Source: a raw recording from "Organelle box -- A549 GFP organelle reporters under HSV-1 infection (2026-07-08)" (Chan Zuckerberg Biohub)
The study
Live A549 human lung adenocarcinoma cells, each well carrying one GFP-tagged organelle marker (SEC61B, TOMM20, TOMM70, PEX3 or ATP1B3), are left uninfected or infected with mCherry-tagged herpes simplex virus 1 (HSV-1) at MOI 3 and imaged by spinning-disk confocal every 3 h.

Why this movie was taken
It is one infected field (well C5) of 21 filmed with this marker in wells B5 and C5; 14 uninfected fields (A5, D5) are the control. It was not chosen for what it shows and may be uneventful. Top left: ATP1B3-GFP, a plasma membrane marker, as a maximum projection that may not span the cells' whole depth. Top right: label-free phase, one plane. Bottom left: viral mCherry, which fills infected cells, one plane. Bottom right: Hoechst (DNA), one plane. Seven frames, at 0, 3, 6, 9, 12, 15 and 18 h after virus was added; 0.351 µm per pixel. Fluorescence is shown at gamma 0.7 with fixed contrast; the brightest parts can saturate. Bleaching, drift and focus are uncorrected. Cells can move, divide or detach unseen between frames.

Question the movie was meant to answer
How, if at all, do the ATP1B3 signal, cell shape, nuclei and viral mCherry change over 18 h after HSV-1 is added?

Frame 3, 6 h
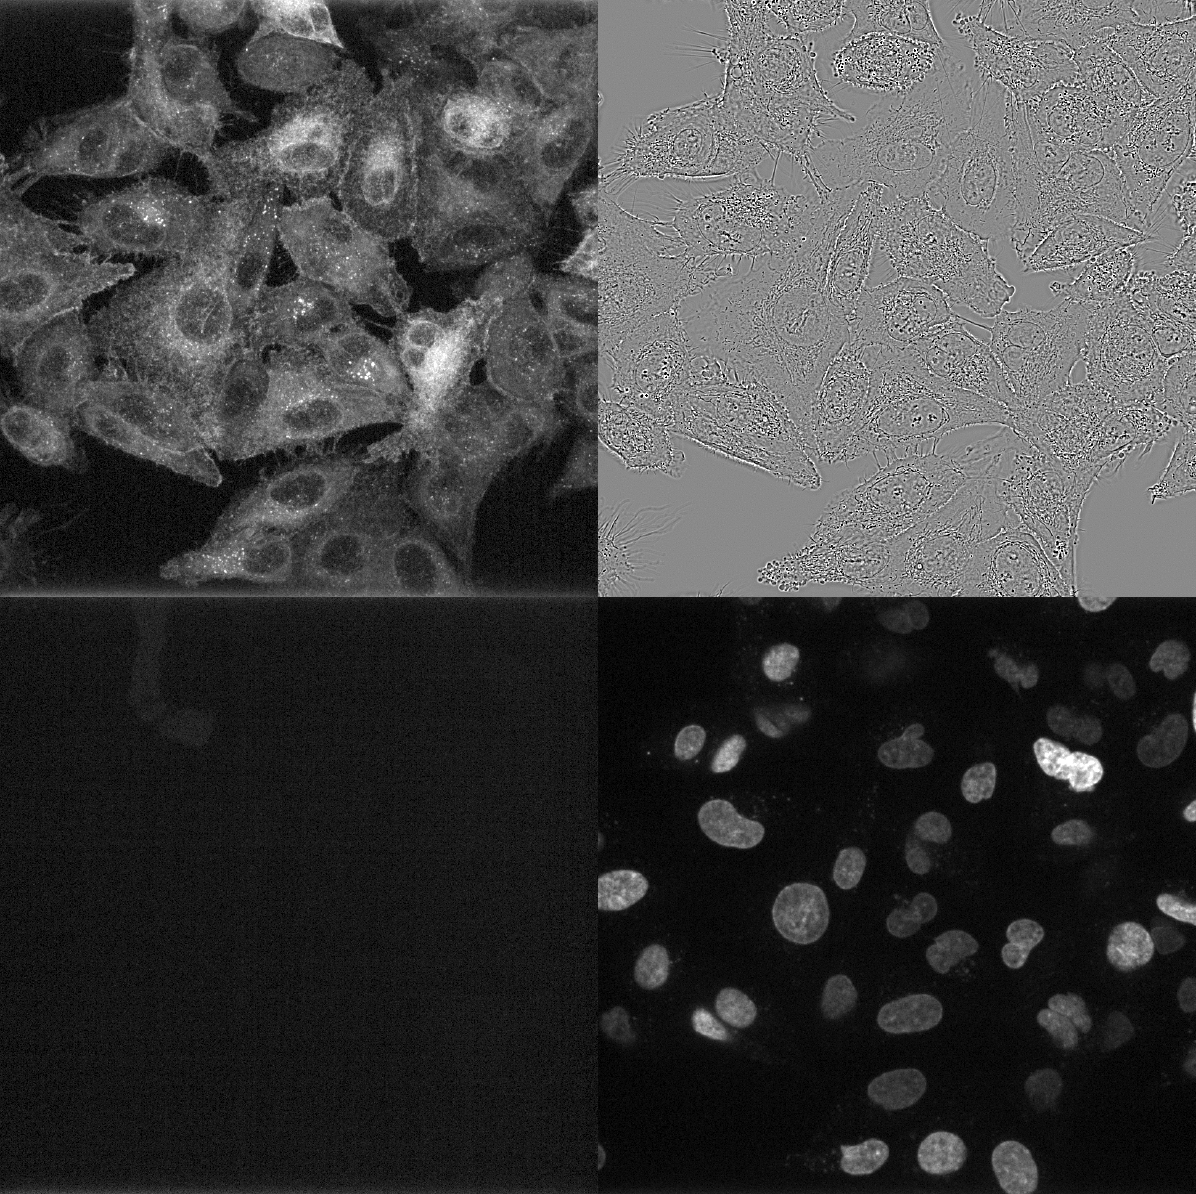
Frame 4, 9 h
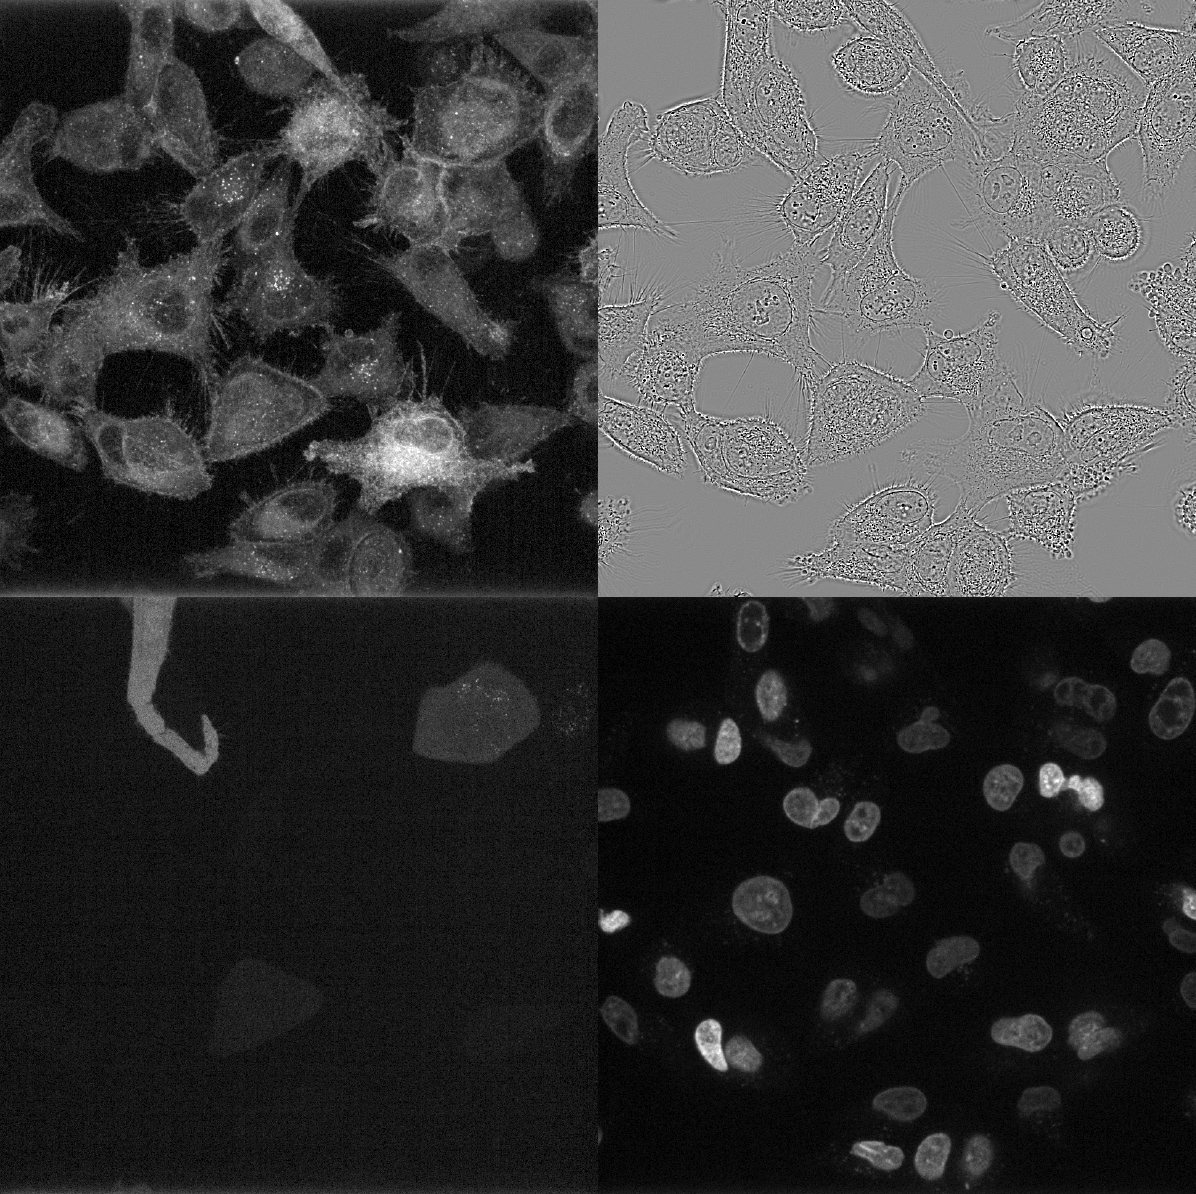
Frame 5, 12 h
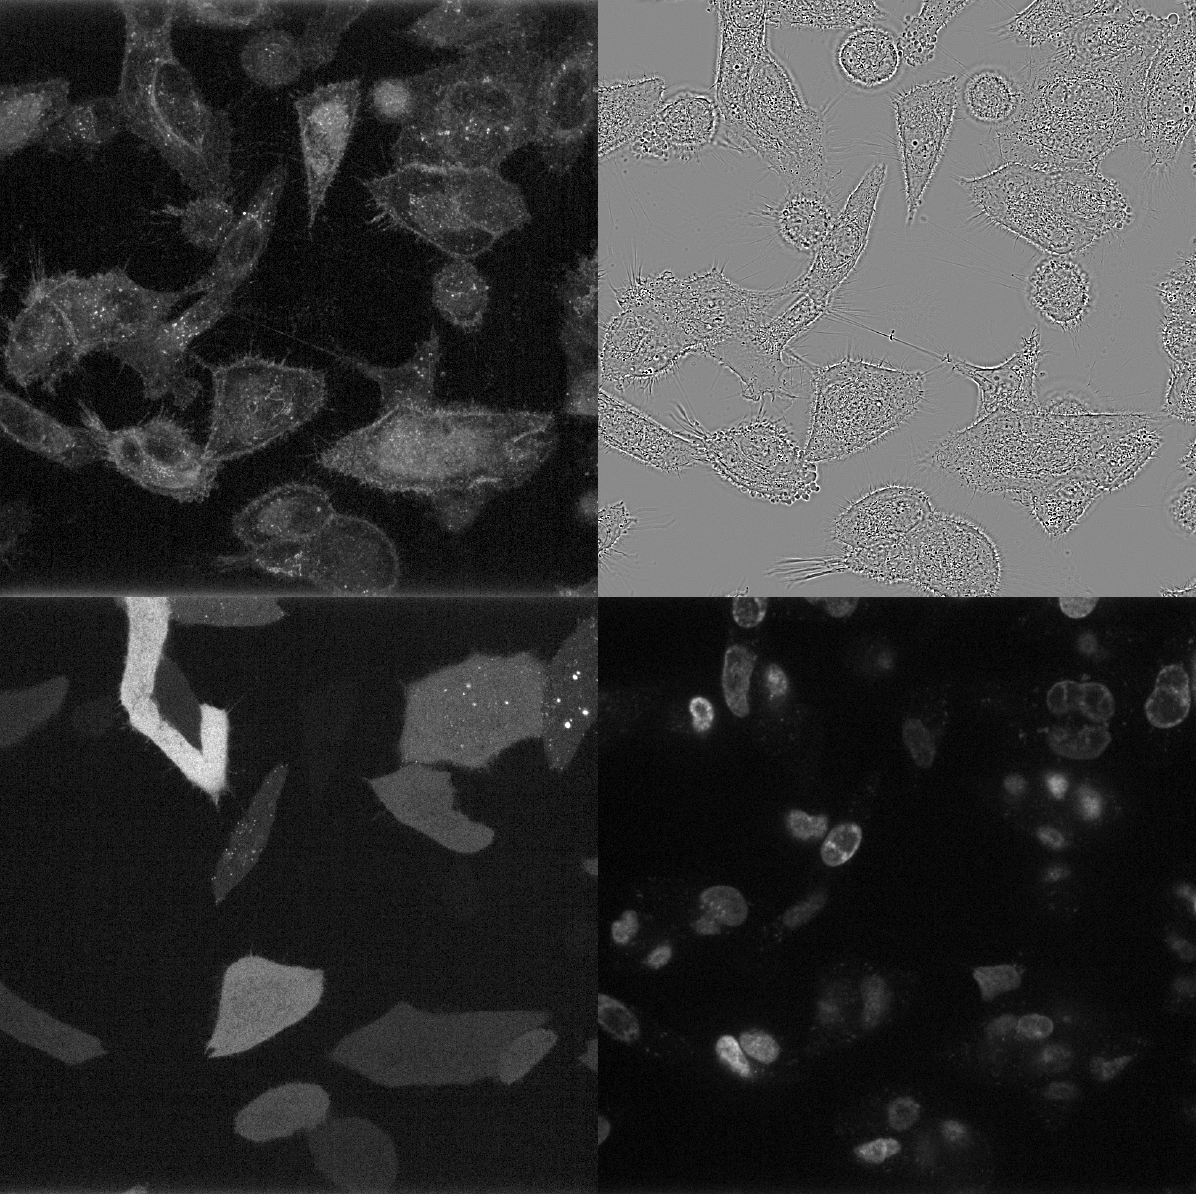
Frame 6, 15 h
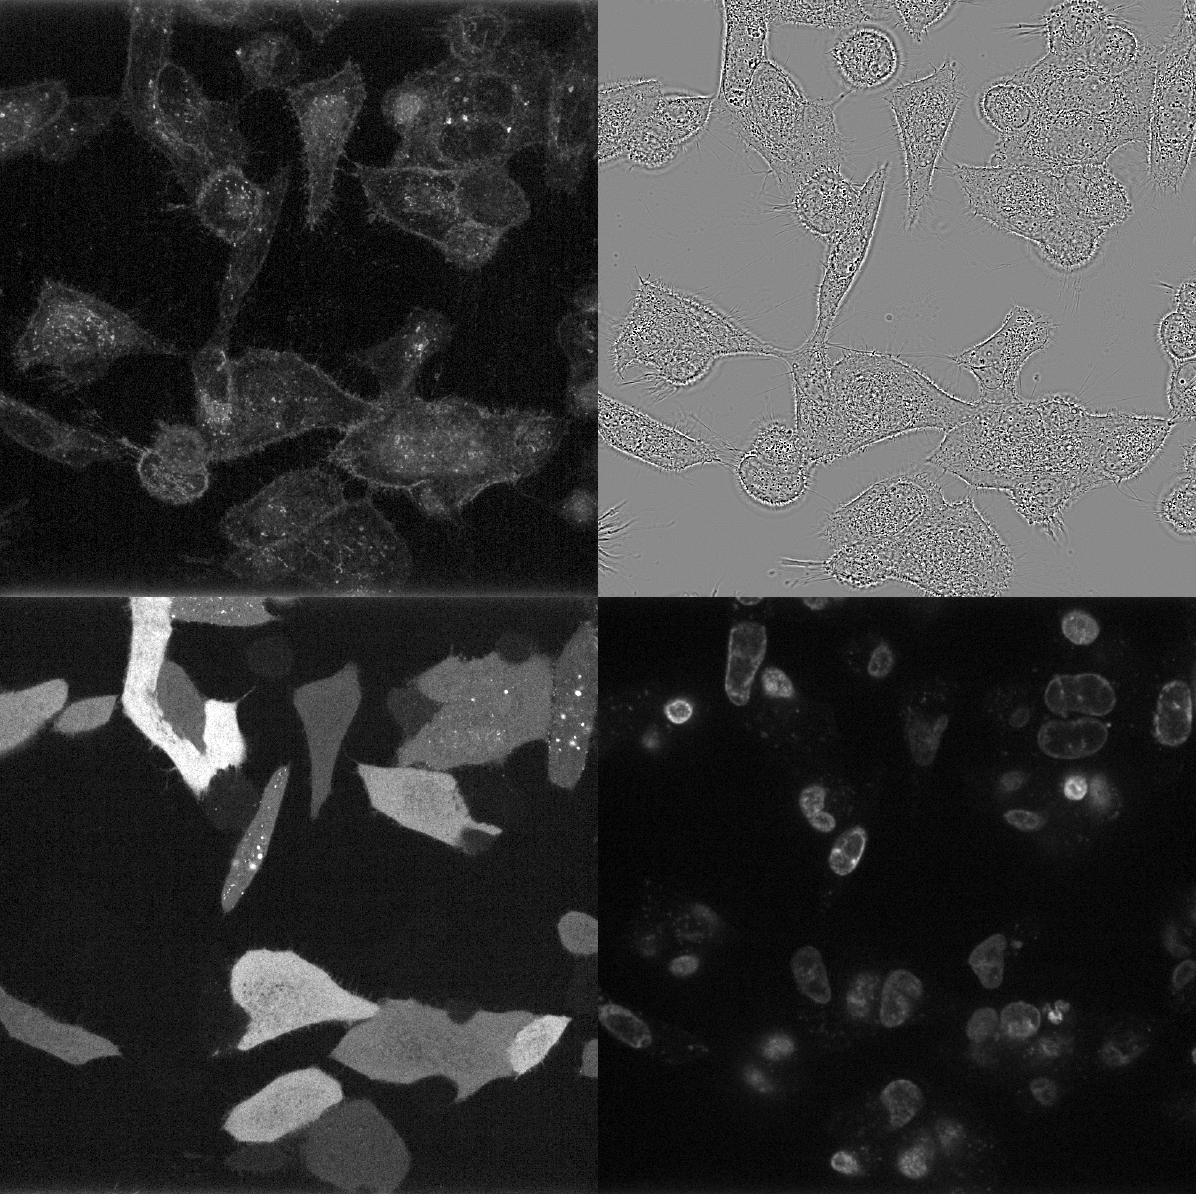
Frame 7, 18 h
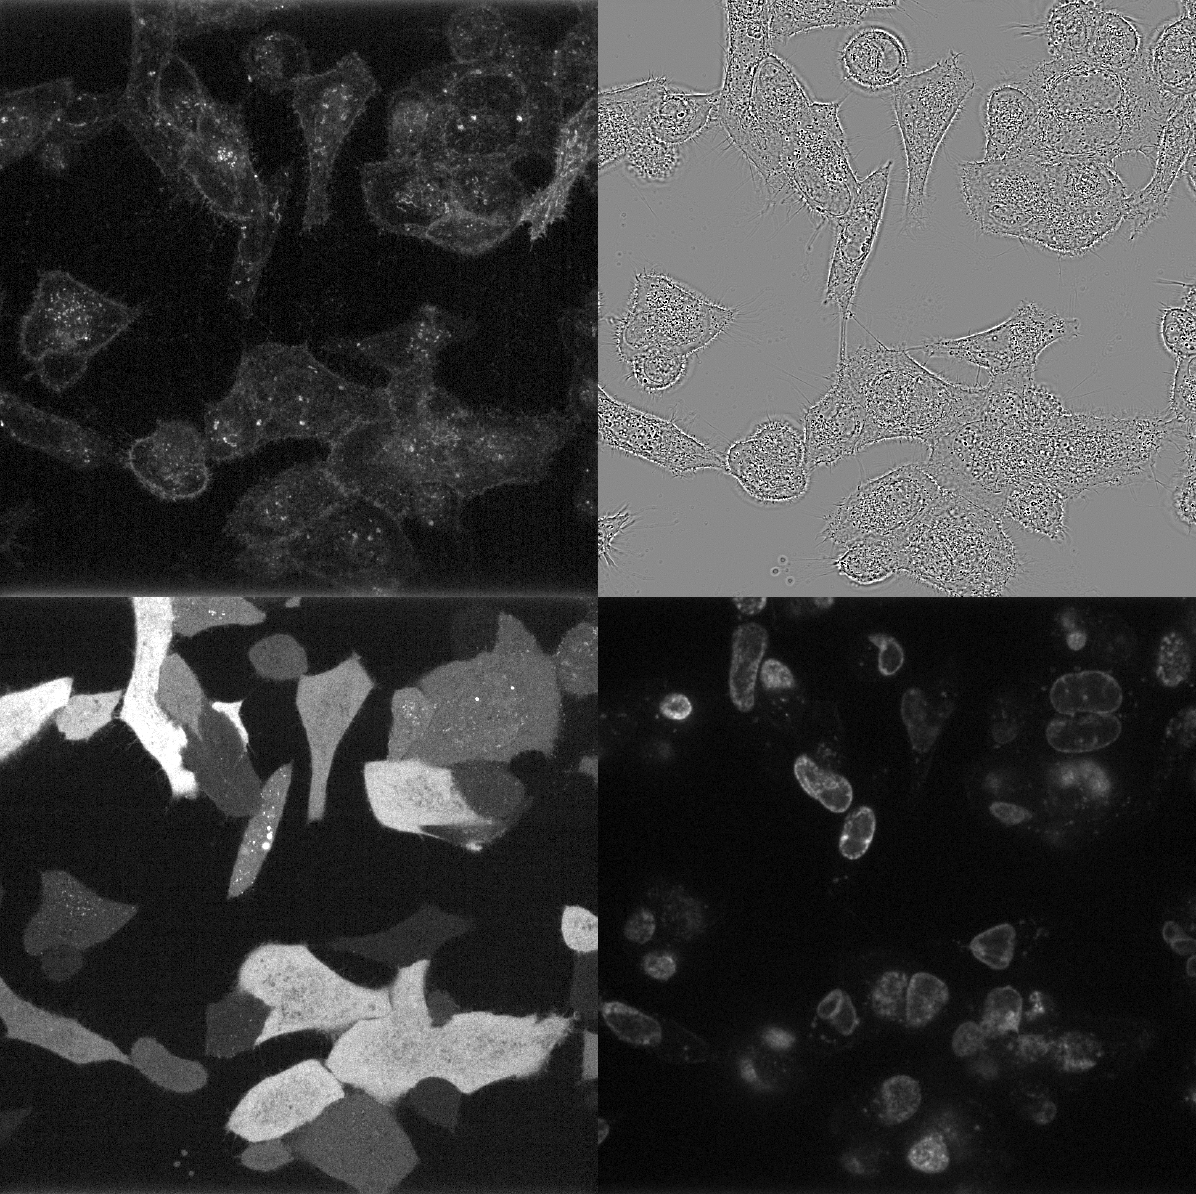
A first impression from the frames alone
ATP1B3 loss is field-wide and uncoupled from each cell's mCherry level. Mean ATP1B3 over cell areas falls by about a third by 6 h and by about three-quarters by 18 h, against 11-26% at 18 h in uninfected fields. Yet mCherry-positive areas are no dimmer than negative ones, and the late-expressing kite cell also loses its haze. If late viral output drove the loss, the brightest expressers should lose most. An early host-shutoff step common to all infected cells fits better, with tagged pump turning over without replacement. Thinning, endocytosis or a paracrine effect also remain possible.

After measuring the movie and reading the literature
Sodium-pump glow fades, with or without viral red
In four of four herpes-exposed fields the fluorescent sodium-pump subunit faded to about a quarter by 18 hours, and it also faded in seven of seven tracked cells that stayed below the viral-protein threshold, although cells that lit up early tended to fade sooner.

Three limits come first: nothing here tests the mechanism, total pump per cell was not measured, and cells without mCherry cannot be called uninfected.

ATP1B3 is a beta subunit of the sodium pump. In 4 of 4 HSV-1 fields from two wells its GFP haze falls to 22-25% of the starting value by 18 h over cell areas, and to 17-23% in perinuclear rings; 2 of 2 uninfected fields keep about 74-86%. All 38 hand-tracked cells end dimmer than they began. Bleaching and saturation cannot be the main cause. Projection is harder to dismiss: the maximum projection may not span rounded cells, although cells that stay spread or elongated also fade. How early the infected fields depart from controls depends on the measure: not at 3 h by mask, possibly at 3 h by ring, clearly by 6 h in both.

Is the fading independent of each cell's viral mCherry? The pooled data say nearly so: positive and negative nuclei are equal at 9 and 15 h, positives are slightly dimmer at 12 h (0.92, p=0.04), and among positives GFP even rises weakly with mCherry at 18 h. Tracks say otherwise in mid-infection. Cells that turn on early are dimmer at 12 h (rho 0.45, p=0.005), and from 9 to 12 h cells already on keep 54% against 79% (19 and 18 cells, p=0.005). But this holds alone in one of three fields, vanishes after 12 h, and the step at onset beyond clock time is not significant (x0.88, p=0.10). Nor is there one clock: 5 of 32 cells had not fallen at 12 h. So 'uncoupled' is too strong and 'driven by onset' is unproven.

Seven tracked cells stayed below the mCherry threshold to 18 h. Seven of seven faded, to 0.20-0.64 of their 6 h value. They come from two fields, and three have weak points (overlap, thinness, a near-threshold signal). In the four inspected the nuclei are in focus without obvious margination by eye. Detectable mCherry therefore seems unnecessary in these cells.

Early host shutoff with pump turnover fits best (inference, about 55%); shutoff is known to start early. Active viral removal, as described for other surface proteins, remains open, and a paracrine effect is untested. The nearest opened paper reports broad host-protein loss by bulk proteomics; its tables were not searched. What is left as new is the live, cell-by-cell time course and the loss in mCherry-negative tracked cells. The record reports neither.

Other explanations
1) Active removal (endocytosis and degradation driven by viral proteins, for example pUL56 with NEDD4-family ligases), about 25%. For: faster loss around onset at 6-12 h, puncta as haze fades. Against: loss in 7 of 7 tracked cells without mCherry, unless early viral proteins act there. ATP1/ATPase keyword passages in PMC7539533 and PMC13644772 returned no ATP1B3 entry; tables not searched.
2) Paracrine, stress or medium effect in truly uninfected cells, about 10% as main cause. For: mCherry-negative cells lose signal. Against: MOI 3 should leave few cells without virus (expectation, not measured).
3) Shape, focus or projection, about 7% as main cause. Infected cells round and the projection may not span their depth, so apical membrane may be missed; uninfected controls stay flatter and do not test this. Against: cells that remain spread or elongated (kite, b9) also lose signal, and retraction should concentrate membrane.
4) Bleaching, about 3% as main cause: controls keep about 74-86%. It may explain part of the early fall.
5) Late viral output as sole driver: disfavoured by 7 of 7 never-positive tracked cells and by pooled equality; not excluded as a modifier.

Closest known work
NEAREST: PMC7539533 (opened by keyword): HSV-1 temporal and plasma-membrane proteomics in keratinocytes; 496 human proteins down >2-fold, most changes late, pUL56-driven surface remodelling. Same: broad host and surface protein loss. Differs: bulk, MOI 10, no ATP1B3 in passages returned; tables not searched, so ATP1B3 may be listed there. Left as new: live single-cell time course of this marker, and loss in 7 tracked cells without detectable viral mCherry.
PMC7925104 (opened by keyword): vhs and transcription shutoff kinetics. Same: proposed cause. Differs: RNA, fibroblasts, MOI 10.
PMC3838292 (opened by keyword): vhs important for depletion of tetherin mRNA and protein; some reduction without vhs. Same: a membrane protein lost. Differs: other protein.
PMC6570482 (opened by keyword): single-cell HSV-1 heterogeneity, 55% ICP4+ at MOI 2. Same: asynchronous onset. Differs: no membrane protein readout.
PMC13644772 (opened by keyword): pUL56 removes voltage-gated channels in neurons. Differs: not the pump in passages returned.
PMC11946196 (opened by keyword): HCMV induces pump alpha3. Differs: virus, subunit, direction.
PMC8283768 (not opened, abstract): pump beta-subunit ubiquitination and degradation in hypercapnia; not viral.

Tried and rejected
Pooled mask comparison of positive and negative area rejected as the main test: it mixes thin edges, halo and out-of-plane cells. Its negative medians are lower at 15-18 h in all four fields, against coupling. Display saturation and bleaching as main cause rejected.
Limits: ring automation scored two 'positive' nuclei in uninfected D5_1 at 12 h and one each in C5_6 and B5_6 at 3 h. Hand tracking was not blind; steps are 3 h, so identities may be wrong and onset is known only to 3 h. B5_6 and control cells were not hand-tracked. Chromatin in never-positive cells was judged by eye in 4 of 7 and not measured; c9, c12, c13 were not inspected in crops. In the variance model, never-positive cells were given a notional onset after the last frame.
Could processing have made it? Partial-depth maximum projection could exaggerate loss in rounded cells and the single mCherry plane could hide weak expression. Fixed contrast and gamma cannot, since controls share them. Median discs ignore puncta and rim, so 'loss' means loss of haze; total GFP per cell was not measured.

